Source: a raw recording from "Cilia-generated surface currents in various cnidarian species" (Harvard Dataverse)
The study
Live cnidarians of many groups, including corals, anemones, zoanthids, octocorals, hydrozoans and jellyfish, were filmed after a concentrated suspension of fluorescent beads was applied, to trace any water movement along the body surface. There are usually three specimens or colonies per species; no treatments or controls are recorded.

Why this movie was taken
It is one recording of this survey, not chosen for what it shows. Zoanthids are colonial polyps, each with an oral disc fringed by tentacles (general knowledge). Beads are 63-75 µm; the time of application is not recorded. Single-view magnified colour video under red fluorescence lighting: beads are bright dots, clumps or clouds, or discs when out of focus. Cilia are not labelled and no tissue stain is recorded. About 13 µm/pixel (inferred). 293 frames, 0.1335 s apart, 0 to 39.0 s, assuming 29.97 frames/s is real time; one frame in 4 kept, dark margins cropped. Orientation is unknown; the round black border is the edge of the optics. Whole-view shifts and focus or brightness changes can come from the camera or operator. Beads can also move by sinking, leftover flow or the animal's movements, and can stick in mucus.

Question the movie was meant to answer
Do beads move along this animal's surface, and if so, where and in which direction?

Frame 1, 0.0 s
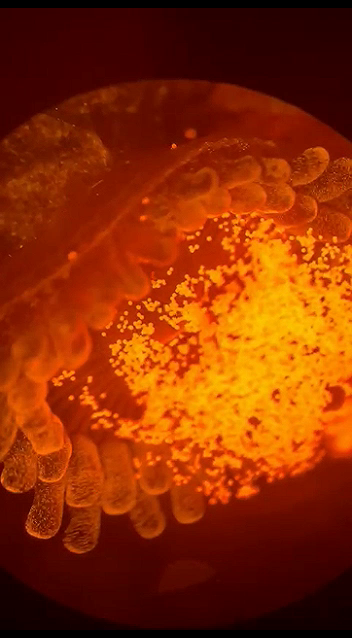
This is an expanded zoanthid polyp with a flat oral disc ringed by short, blunt tentacles, which overlap at the margin in what looks like the two alternating cycles typical of zoanthids. In anthozoans generally, a slit-shaped mouth lies near the disc centre, and the ectoderm of the disc carries cilia and mucus-secreting cells. Their beating can drive a thin layer of water or mucus over the surface, toward the mouth when feeding or toward the rim when shedding sediment, while slower muscles bend tentacles and fold the disc. The grainy texture of the tentacles may come from symbiotic algae, though nothing here identifies them.

The beads test whether such transport exists. At 63-75 µm they are heavy enough to settle, so steady travel across the disc, independent of the tissue, would point to cilia.

Now the polyp is open despite a heavy load: beads cover much of the disc as a dense sheet, breaking up into clusters and single beads toward one side, where a strip of bare disc separates them from the tentacle bases. The tentacles in view are largely clean. The clumping could reflect mucus or simply crowding, and the mouth is not identifiable beneath the load. One frame cannot say whether the bare strip was cleared or never covered.

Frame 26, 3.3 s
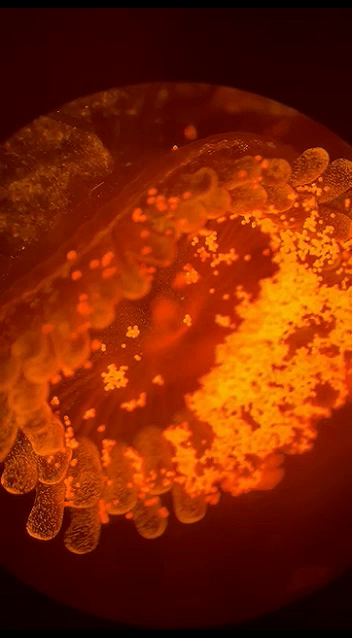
The polyp's disc is being cleared outward from its centre, the direction expected of sediment shedding rather than feeding. The dense sheet's inner edge has retreated by 1 mm or more toward the far rim, while beads on the opposite side have travelled the other way and now dot tentacles that were nearly clean. The tentacles barely move, so muscular folding or a shift of view cannot explain this divergence.

Cilia beating toward the rim are the likeliest motor, at a few tenths of a millimetre per second. Leftover flow from bead application, or beads rolling off a domed disc, could also spread them outward and remain possible.

Transport is uneven: a few clusters lag on the inner disc, one creeping outward as a compact unit, which suggests adhesion, perhaps by mucus. Clearing exposes radial lines, probably where mesenteries attach beneath. A blurred patch over the centre shifts against the disc and is probably an out-of-focus clump, not the mouth, which is still not identifiable. Beads are not converging on the centre.

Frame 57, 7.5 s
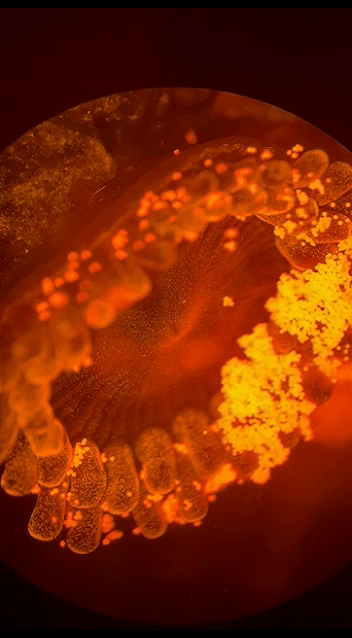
The polyp has now cleared nearly all of its oral disc, and its tentacle crown has become the collecting zone. The dense sheet has split into two masses over the far tentacles. A compact cluster crossed the opposite side of the disc at about 0.3-0.4 mm/s, slowed to 0.2 mm/s or less at the tentacle bases and strung out along the gap between two tentacles. Gaps like this may serve as exits.

The last lagging cluster is informative: it crept away from the centre at under 0.1 mm/s, then sped up to nearly 0.4 mm/s toward the far rim while the tentacles stayed almost still. Fading flow from bead application should slow down instead, so rim-directed cilia gain support. Late release from mucus could also explain the speed-up, and rolling downslope is not excluded.

The blurred clump over the centre has drifted to the opposite rim. A fine central crease may be the closed slit mouth; no beads enter it.

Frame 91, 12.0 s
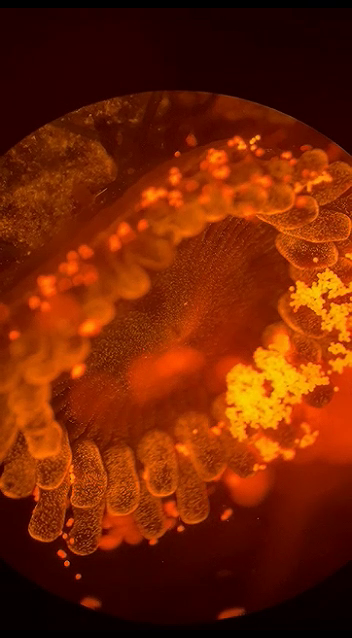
The polyp has moved from clearing its disc to shedding off its tentacles: the last in-focus clusters have left the disc, and beads are passing over the crown. The cluster caught between two tentacles slid along the gap at only about 0.2 mm/s and broke up. A few beads stayed lodged there as a file, a couple crossed onto a tentacle, and the rest dropped lower in the gap. The beads now leaving beyond the tips were ahead of it, which still supports such gaps as exits. Tentacle surfaces are probably ciliated toward the tip, with gravity taking over at the edge: a clump shed next to the lower mass passes behind the tentacle tips and blurs while the focus is steady, so it is sinking.

The far masses thin by losing pieces from their outer margins and re-exposing tentacles, while the lower mass's inner edge barely shifts. This patchy release suggests beads sticking to each other or to mucus.

Blurred clumps over the disc, probably suspended above it, drift together in one direction, inward over one half and outward over the other. The surface beads' divergence is therefore unlikely to be simple bulk flow, although slope could still help. Nothing visibly enters the mouth region.

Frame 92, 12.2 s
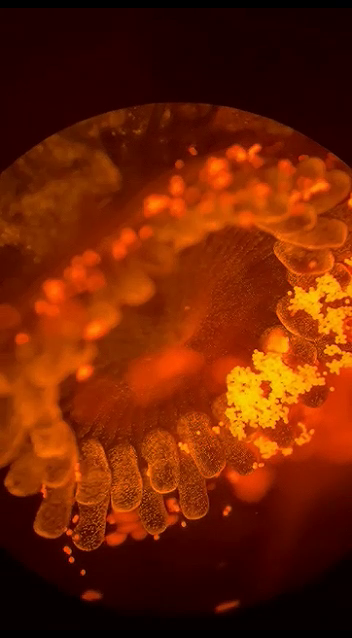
The polyp does not visibly change over this fraction of a second. Its tentacle crown seems to draw in slightly, but the round edge of the optics shrinks too, and the crown opposite the dense masses blurs while the masses sharpen, so this is a refocus with a change of magnification, not muscular contraction. The two dense bead masses keep their outlines against the tentacles beneath them. The beads that left the tentacle gap shift along with the neighbouring tips. At 0.2-0.4 mm/s, cilia would move a bead no more than about its own diameter in this time, so the stillness does not show that transport has stopped.

The uneven blur does show that opposite sides of the crown lie at different depths, so the polyp is probably tilted or cupped. Slope therefore remains a factor, though a simple tilt would not send beads toward opposite rims.

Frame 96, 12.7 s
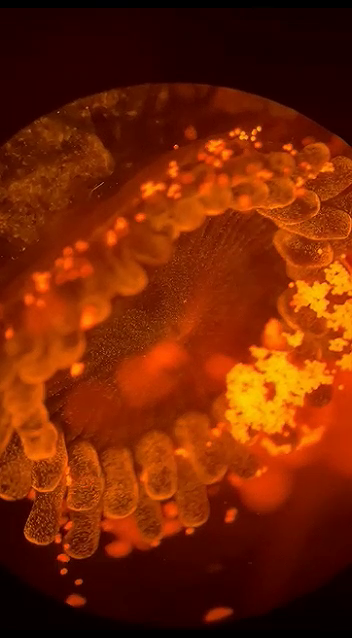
The polyp itself holds still. The focal plane is sweeping across a tilted animal, so the apparent widening of its crown comes with a matching growth of the optical border and is not tentacle extension. The sweep shows that the crown opposite the dense masses has also collected beads: blurred patches there resolve into single beads and small clusters on the tentacles and just beyond their tips. The clumps over the disc stay blurred even where the tissue beneath them sharpens, so they probably do float above it.

As this side sharpens, the dense masses soften, and so does the clump that had sunk behind the tentacles beside them. The focus is thus probably moving up, away from the sunken beads, which puts the dense masses on the polyp's lower side and this crown on its raised side. Gravity could have helped beads reach the masses, but beads gathered here would have travelled uphill, favouring rim-directed cilia over rolling. The focus direction is an inference. No bead travel can be separated from the refocus here.

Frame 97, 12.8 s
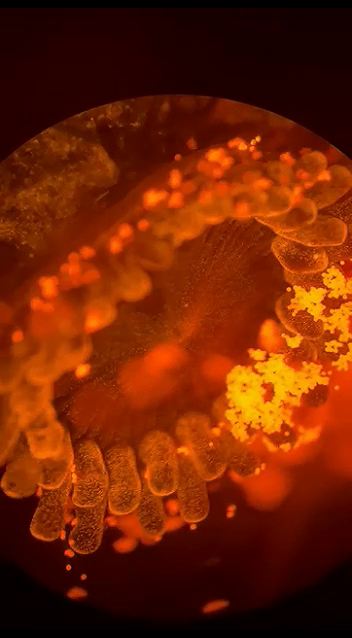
The polyp shows no visible response in this eighth of a second. Its crown appears to draw in only because the focus swings back and the optical border shrinks with it. Beads on the crown opposite the dense masses blur again where they lie, so their fading is not release or sinking. The masses sharpen into packed individual beads with the same outline and internal gap, so the aggregates stay intact, as expected if beads adhere to one another or to mucus.

The two sides exchanging sharpness supports a tilted or cupped polyp. The sunken clump beside the masses sharpens together with them, consistent with the masses lying on the lower side, though depth is read only from focus, so the uphill argument for cilia on the opposite crown stays tentative. The clumps over the disc remain blurred in both focal positions, consistent with floating above it. Beads beyond the tentacle gap shift together with the nearby tips, so no transport of their own can be read here.

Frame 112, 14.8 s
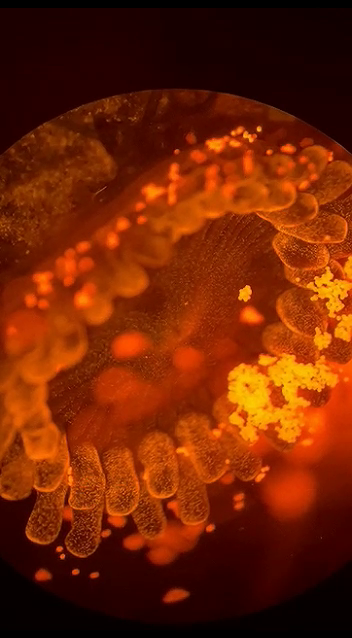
The polyp is still carrying beads outward along its tentacles while the water just above drifts the other way. With focus steadier for most of this interval, a single bead slides along one tentacle toward its tip at about 0.15 mm/s, while that tentacle barely moves. Over the same seconds, blurred clumps above the disc drift together in roughly the opposite direction. A bead moving against the overlying water is unlikely to be carried by leftover flow, so tip-directed cilia gain support, though this is probably the lower side and slope could contribute.

The upper mass retreats outward by about 0.2 mm, baring tentacles. The lower mass also loses outer material, but its inner edge stays put. Beads probably cling to each other or to mucus there, as may the few lodged beside a tentacle and at a tip.

One small clump moves about 0.3 mm/s inward over the disc from between the two masses, sharpening as it goes. It travels with the suspended clumps, so it is probably drifting in the water and changing depth, not being drawn toward the mouth by feeding cilia.

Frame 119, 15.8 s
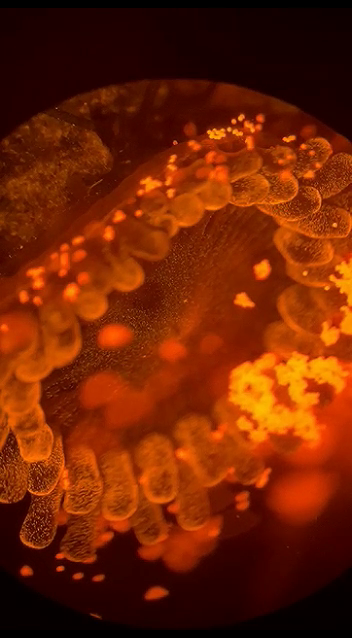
The polyp appears to have water moving in different directions at different heights above its disc. The small clump that sharpened earlier now bears outward, curving toward the crown at about 0.4 mm/s. Its nearby companion moves inward at roughly 0.2 mm/s, while the blurred clumps continue away from the dense masses. One uniform drift cannot produce this divergence. The outward-moving clump may have entered a current driven by cilia near the surface, with water above returning the other way, but an eddy is possible because its height is unknown. My earlier reading that it simply drifts with the suspended clumps now looks incomplete.

The upper bead mass continues to slip outward over the crown, whereas the lower mass holds its inner edge, so release remains patchy. The tentacles show no clear bending. Focus is shifting between sides of the polyp, so the companion's sharpening does not prove it is sinking. Nothing visibly enters the mouth region.

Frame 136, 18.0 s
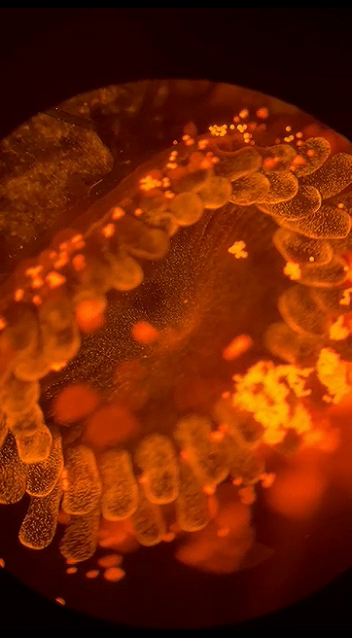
The polyp now shows a repeatable transport route over one half of its disc. The outward-bound clump reaches the tentacle crown, where it slows from about 0.4 to 0.15 mm/s and turns among the tentacles. Its companion then follows a similar course: it moves inward at about 0.25-0.3 mm/s, curves toward the crown and roughly doubles its speed. Two clumps turning one after the other make a chance eddy less likely and a steady, rim-directed current more likely. Cilia probably drive it, with slower return water above, though the clumps' heights are unknown.

A third, blurred clump emerges beside the lower mass and drifts inward at about 0.2 mm/s, so water over the crown may carry some beads back across the disc, making clearance incomplete.

Elsewhere, a bead slips along a tentacle's edge at about 0.4 mm/s while its neighbour stays lodged, consistent with local adhesion. The tentacles barely move, and nothing visibly enters the mouth region.

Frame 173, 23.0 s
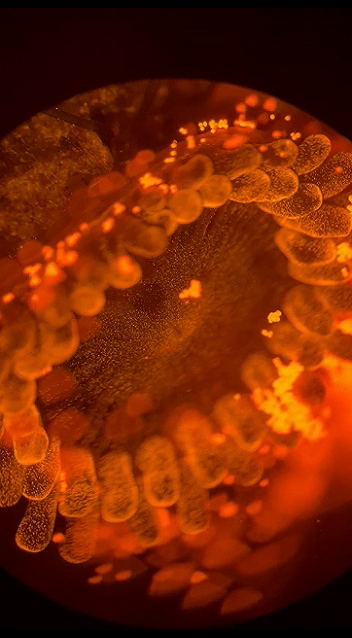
The polyp is still exporting beads across the half of its disc already showing rim-directed transport, while other beads are brought back over it. The companion clump reaches the tentacle bases at about 0.55 mm/s, slows to 0.2, then speeds up again along the tentacles and goes out at the crown. Its predecessor creeps outward at 0.1-0.2 mm/s. The pause at the bases suggests brief adhesion or a step between disc and tentacle currents.

The lower mass shrinks by nearly half, and its inner edge, which had been holding, finally slips outward by about 0.3 mm, so its adhesion was temporary. Yet a small cluster breaks off the top of this mass and moves inward at about 0.25 mm/s, and the third clump sharpens as it crosses mid-disc without visible capture.

Blurred clumps keep appearing over the lower crown and drifting in above the disc, and outside the crown a bead pair drifts across the tentacle tips. The overhead "return water" I proposed may therefore be partly ambient drift, not a closed loop driven by cilia. The companion's opposing path still favours cilia near the surface.

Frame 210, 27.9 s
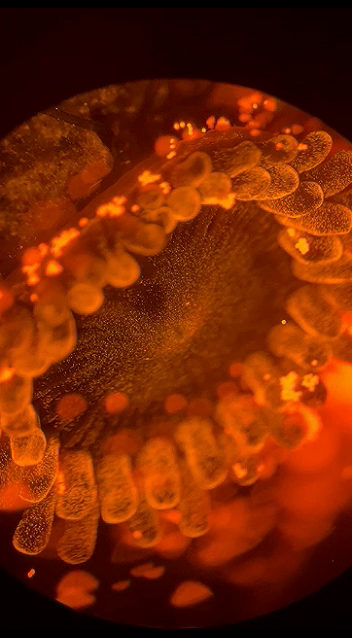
The polyp is completing the disc-to-rim route for two more bead clusters. The small cluster that broke off the lower mass curves back outward at about 0.3-0.4 mm/s, hesitates at the tentacle bases and climbs onto a tentacle. The third clump passes the presumed mouth without capture, speeds up from roughly 0.3 to 0.5 mm/s and reaches the opposite crown, veering along its bases. Their diverging outward paths strengthen the case for cilia on the disc driving flow to several rims, though their heights remain unknown.

The lower mass breaks up: its inner part dwindles to a few clusters as more tentacle is bared. On a tentacle nearby, a cluster barely moves for more than two seconds, then slides tipward at about 0.2 mm/s, as expected if weak adhesion gives way.

Traffic at the tips runs both ways. A bead pair crosses one tentacle's tip and leaves outward, gaining speed from about 0.1 to 0.2 mm/s, while a bead outside the crown drifts inward over another tip, slowing from about 0.25 to 0.15 mm/s. Ambient drift is probably resupplying beads while the surface sheds them.

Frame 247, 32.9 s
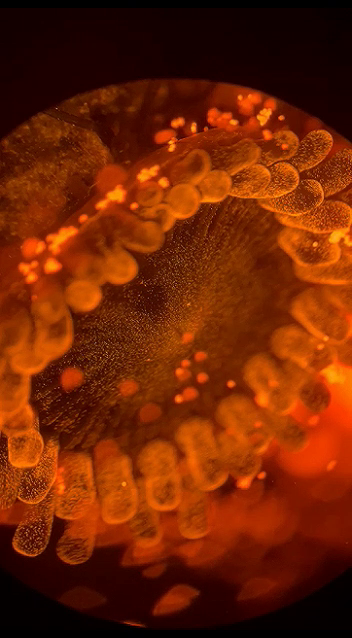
The polyp is clearing the last clusters from its crown while passing water delivers new beads to the disc. The third clump crosses from tentacle bases to beyond the tips, slowing from about 0.5 to 0.1 mm/s among beads already collected there. This slowing suggests that it leaves the ciliary current at the tips or sticks to other beads. The lower mass's remaining large clusters slide off outward, baring their tentacles.

A lone bead repeats the turning route: it leaves the crown inward, curves over the disc and heads back out to neighbouring tentacles at roughly 0.4 mm/s. Its recurrence strengthens the case for a standing, rim-directed current, probably ciliary.

Meanwhile, a loose group of beads drifts inward from the crown at about 0.2 mm/s without yet turning back; some of them sharpen, so their height is changing, though focus alone cannot say whether they rise or settle. The bead from outside the crown slows only slightly, to about 0.15 mm/s, and passes from one tentacle to the next without pausing, so it is probably riding above the tissue. Tentacles barely move, and no beads visibly enter the presumed mouth.

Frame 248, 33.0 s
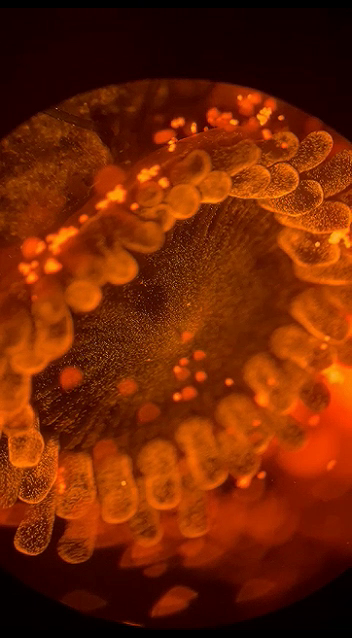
The polyp begins to contract. Within this eighth of a second, tentacle tips around the crown shift inward together by about 0.01 mm, while the disc, the surroundings and the border of the optics stay still, so this is the first sign of muscular withdrawal and not a refocus. The movement is small but well above the tentacles' stillness in the preceding half second, and its appearance on opposite sides of the crown at once suggests fast conduction, probably through the nerve net.

The interval is too short for beads travelling at 0.2-0.5 mm/s to go more than about their own diameter. The loose beads over the disc still shift slightly inward from the crown, in the same direction as before, and are carried by water and not by the animal's movement. The step is too small to show whether they are entering the rim-directed current or settling.

The single bead on a tentacle and the file wedged between two others keep their places relative to the tissue. That is compatible with adhesion, but too brief to establish it. The presumed mouth stays free of visible beads.

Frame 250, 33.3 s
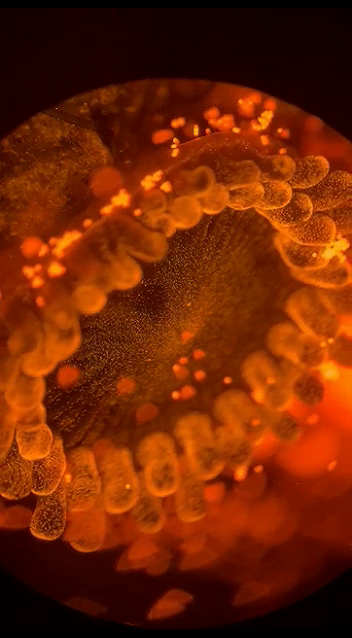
The polyp now contracts strongly: tentacles around much of the crown pull inward together within a quarter of a second. Tips on opposite sides move about 0.1-0.25 mm toward the disc, fastest in the first half of the interval, at up to about 1 mm/s. The optical border and the beads hanging over the disc hardly move, so unlike the earlier refocusing this is muscular.

Some tentacles shorten as well as swing inward, baring a smooth band of body margin outside them. Longitudinal tentacle muscles probably act, perhaps with the marginal sphincter, and the near-simultaneity suggests nerve-net conduction. Bead contact could have triggered it, but so could a disturbance or spontaneous activity.

A bead and a cluster on one tentacle ride inward with it, as expected if attached, while most beads beyond the crown shift little. Bead movement near tentacles can no longer be credited to cilia alone.

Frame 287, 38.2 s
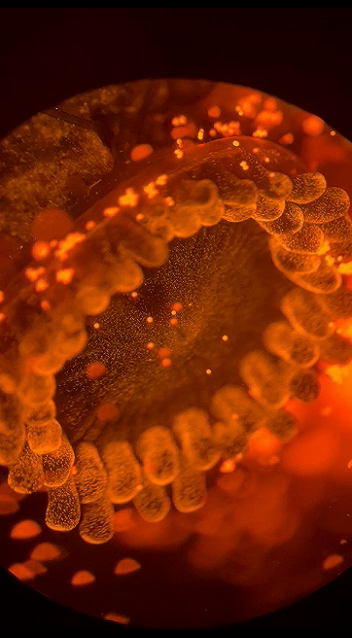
The polyp holds its contraction instead of re-extending. Its tentacles finish pulling in within about the first second, by up to 0.45 mm in all, then stay drawn in for four more, with the body margin bared and the disc still exposed. This partial, sustained withdrawal suggests lasting muscle tone, with no full closure.

Transport continues regardless. Beads from the loose group sharpen near the centre, then fan toward different parts of the opposite crown. One accelerates from about 0.35 to 0.6 mm/s and disappears among the tentacles. Blurred beads, probably higher up, drift only about 0.1 mm/s the same way. With the crown nearly still, this points to faster, rim-directed ciliary flow near the disc, although ambient drift contributes. Two more beads enter inward from the crown at about 0.3 mm/s, so resupply persists.

A bead on one tentacle rode inward, stalled, then slid tipward at about 0.1 mm/s after tentacle movement had stopped, while a neighbouring cluster stayed wedged. Ciliary pull overcoming weak adhesion is likely, but gravity is possible. Nothing visibly enters the presumed mouth.

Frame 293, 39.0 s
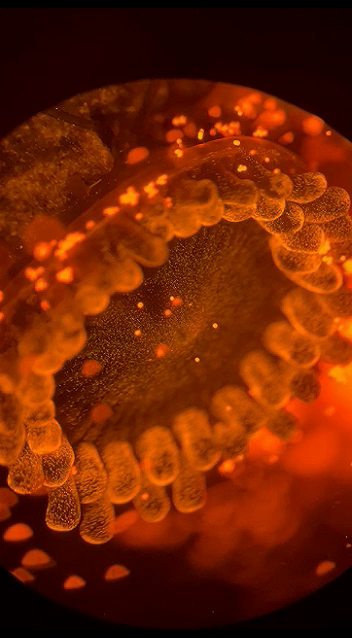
The polyp keeps its tentacles drawn in to the end of the recording, while water close to its disc still sweeps beads across to the opposite rim. Four in-focus beads travel the same way at about 0.25-0.35 mm/s, including the two that recently entered from the crown, and two ahead of them disappear among the tentacles. Blurred beads, probably higher up, drift only 0.1-0.15 mm/s, consistent with a faster ciliary layer near the tissue. However, these beads share one direction, so this interval alone cannot exclude ambient flow.

The crown offers a partial contrast: one bead slips tipward at just under 0.2 mm/s off one tentacle's edge onto its neighbour, away from the disc and so against the beads' inward entry on this side, while a nearby cluster stays wedged. Tip-directed cilia against patchy adhesion is likely; gravity is not excluded, since this is probably the polyp's lower side.

Overall, beads do move along the polyp, mainly from disc to rim to tentacle tips, with ambient water resupplying some. No capture at the presumed mouth is visible, so the pattern fits shedding, not feeding.

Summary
This open zoanthid polyp shed a heavy bead load outward, from disc to crown to tentacle tips. Cilia on the disc and tentacles are the likely motor, with weak adhesion, perhaps by mucus, delaying release; neither was seen directly. At 0-7.5 s the dense sheet left the disc toward different rims, mostly at a few tenths of a millimetre per second, and split into two masses on the crown. By 12 s one cluster had slid into a gap between two tentacles and broken up, leaving a lodged file, while beads ahead of it passed out beyond the tips. The masses then eroded patchily, the lower one breaking up by 28-33 s, and shed clumps sank below the crown. From 14.8 s, beads over the disc showed layered flow: several drifted inward from the crown at 0.2-0.3 mm/s, turned and left toward the rim at about 0.3-0.55 mm/s, while blurred, probably higher beads moved slower or the other way. Passing water kept delivering beads. From 33.0 s the tentacles pulled in by muscular contraction, largely within a second, and stayed drawn in to 39 s, while beads kept crossing the disc. No bead visibly entered the presumed mouth.

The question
Partly answered. Beads do move along the polyp: outward across the disc to several rims (0-7.5 s), then tipward along tentacles and the gaps between them (7.5-14.8 s, again at 37-39 s). Divergence, little tentacle movement before 33 s, beads gathered on the probably raised side of the crown, a bead moving against overlying drift (14.8 s) and repeated turning routes (15.8-32.9 s) favour rim-directed ciliary currents. The movie does not prove cilia: they are unlabelled, bead heights are unknown, the polyp is probably tilted with the dense masses on its lower side, and application flow, sinking and ambient drift may contribute. Focus sweeps (12.2-12.8 s and around 15 s) and contraction (33.0-34.3 s) cannot be read as surface transport. Frames at 38.2-39.0 s show mostly one shared direction, so they are weaker evidence.

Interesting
First, beads drifted inward above the disc, then turned and sped up toward the crown (15.8-32.9 s). This could mean a thin, fast ciliary layer beneath slower water, which could return shed particles; in stony corals, cilia are known to drive vortices close to the tissue (PMC7200650). The turns are clear, but their cause is only moderately certain. Side-view particle tracking in still water, before and after reversibly stopping the cilia, would test it.

Second, beads stalled at tentacle bases and on tentacles, then moved on abruptly, and one cluster broke up in the gap between two tentacles, leaving some beads lodged (7.5-12 s). Mucus may set the pace of shedding, and gaps may act as both exits and traps. The stalls are well supported; mucus is a guess. Mucus staining, mucus removal and exit mapping across polyps would help.

Third, the tentacles contracted almost together from 33.0 s and stayed in, yet transport continued. Ciliary clearance may not need full expansion. The contraction is certain; its trigger and independence from cilia are not. Repeated touch with and without beads, measuring near-surface flow, could test this.

